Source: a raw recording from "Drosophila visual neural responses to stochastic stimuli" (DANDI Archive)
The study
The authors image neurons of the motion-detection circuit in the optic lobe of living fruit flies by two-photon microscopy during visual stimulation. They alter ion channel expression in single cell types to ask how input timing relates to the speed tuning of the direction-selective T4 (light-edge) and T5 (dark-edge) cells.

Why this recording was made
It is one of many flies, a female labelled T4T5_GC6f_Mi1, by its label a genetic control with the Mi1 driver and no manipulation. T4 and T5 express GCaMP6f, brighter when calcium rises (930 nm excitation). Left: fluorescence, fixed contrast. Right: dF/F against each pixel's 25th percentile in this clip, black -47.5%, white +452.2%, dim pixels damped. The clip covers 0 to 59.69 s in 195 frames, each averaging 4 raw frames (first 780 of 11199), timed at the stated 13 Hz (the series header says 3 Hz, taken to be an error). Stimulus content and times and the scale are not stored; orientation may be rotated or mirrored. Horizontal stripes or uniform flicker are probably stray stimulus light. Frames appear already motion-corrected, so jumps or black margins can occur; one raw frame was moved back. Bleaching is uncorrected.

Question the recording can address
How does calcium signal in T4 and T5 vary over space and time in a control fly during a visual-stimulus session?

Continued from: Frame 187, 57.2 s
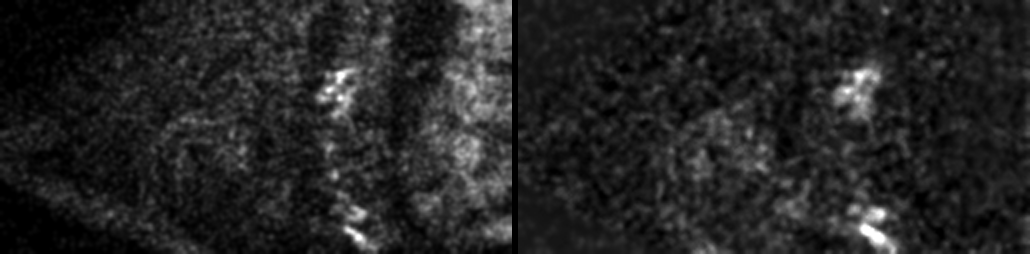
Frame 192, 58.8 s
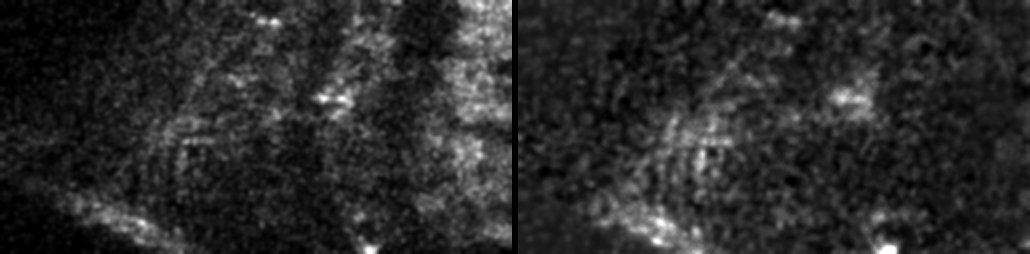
T4 and T5 begin to let this calcium episode run down in the narrow band, while the tapering neuropil takes it up. The upper-middle cluster stays strong for about a second, through 58.2 s, then shrinks to about 60% of its peak by 58.8 s. That probably reflects input to those columns ending and calcium being cleared. No chain of beads follows below it, so this episode gives no clear downward order. The pair at the band's lower end also dwindles. A small patch low in the neuropil rises at 57.5 s and fades by 58.5 s, in the place where one lit at 9.2 s.

The neuropil gains as stimulus light rises. The strip along the lower margin brightens steadily, several arched fibres light, and a spot appears at the neuropil's top. Each lies where it did in the earlier light rises, and the cell-body region stays in register, so calcium in T4 dendrites, fibres and terminals is a better explanation than a change of focus.

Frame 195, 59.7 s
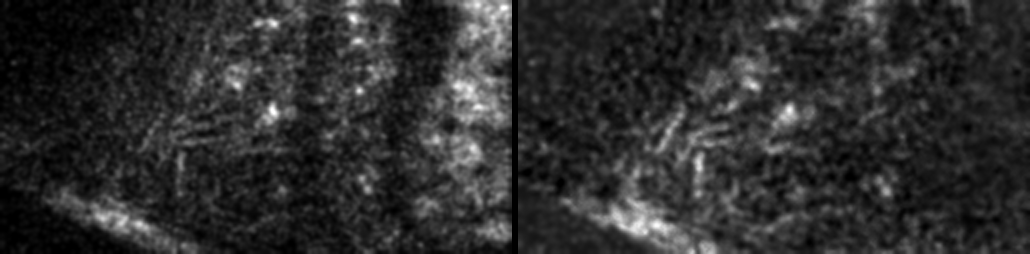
T4 and T5 activity shifts from the narrow band to the neuropil as this episode continues. In the band, the upper-middle cluster flattens to a diffuse remnant at 59.1 s and is nearly gone by 59.7 s. Meanwhile the compact spot at the facing neuropil edge is clear by 59.1 s, dips slightly, then brightens by 59.7 s, and a patch above it strengthens into two small foci. This looks like fresh calcium entry into terminals as input to the band ends. The late neuropil response differs from the sixth episode, when the neuropil faded first, so there is no fixed order between compartments.

The same handover, from band to compact spot and patch, took place at 10-12 s, at the same stage of the first rise in stimulus light. The arched fibres and the lower margin strip are bright again as they were then. A repeated light edge driving the same T4 cells would explain all of these, while the tissue itself stays in register. A small lower-band spot at 59.7 s is seen only once, and the clip ends before this episode resolves.

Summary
T4 and T5 compare light-edge and dark-edge inputs from neighbouring columns and send direction-selective signals to the lobula plate. Here their GCaMP6f reports local, brief calcium entry followed by clearance, locked to changes in the stimulus.

A short response at 0.3-0.6 s follows the start of recording and decays over several seconds. Larger active periods begin near 8, 20, 32, 45 and 57 s. Stray stimulus light outside the tissue rises from about 9, 33 and 57 s and falls from about 21 and 45 s, each over several seconds, so activity accompanies brightening or darkening and stops when the screen is steadily bright or dark. Most hotspots in the narrow band and tapering neuropil rise and fade within one to three seconds. Band activity moves downward at 12.3-14.5, 33.8-37.5 and 46.2-48.0 s, and the neuropil edge moves downward at 33.2-34.8 s but upward at 23.7-26.5 s. At 57.2 s the pattern is split, and the order between band and neuropil is not fixed.

The realigned tissue stays almost still, so movement explains little of this. The last episode is unfinished at 59.7 s.

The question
The movie answers it in part, and better than the missing stimulus log suggests. In this control fly, calcium is patchy in space and appears about every 12 s, alternately with rising and falling light. The same light cycle appears in recordings from other flies. Light edges probably drive T4 in the rises and dark edges T5 in the falls. The strip along the lower tissue margin responds mainly to rising light and the upper outer margin to falling light, here and in a second control, as T4 and T5 dendrites should. The best evidence for ordered recruitment is 23.7-26.5, 33.2-34.8 and 34.2-37.5 s.

The recording cannot show direction or speed tuning, because edge direction and speed are not stored and the layers are not marked. One control cannot show what channel manipulation changes.

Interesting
1. The rises at 8-12 s and 57-60 s follow the same script: band end, band hotspots and arched fibres, then the compact neuropil spot with the patch above it. The rise at 32-37 s shares some sites but moves differently, perhaps because its edge moved another way. Confidence is good that sites repeat, low about direction. The stimulus log, or the rest of the session, would test it.

2. Thin neuropil fibres brighten in fixed positions, some with rising light, one straight neurite mainly with falling light. They are visible faintly at rest, so they are probably T4 and T5 neurites carrying calcium rather than smear. A small focus change cannot be fully excluded; a calcium-insensitive red marker and a z-stack would check.

3. The strongly labelled region is probably the cell bodies in the lobula plate cortex. It changes little overall, but a few rounded profiles respond, the clearest about doubling at 12.9 and 33.8 s and not during the light falls, so it may be a T4 cell body. Confidence is moderate; separate T4 and T5 labels would settle it.

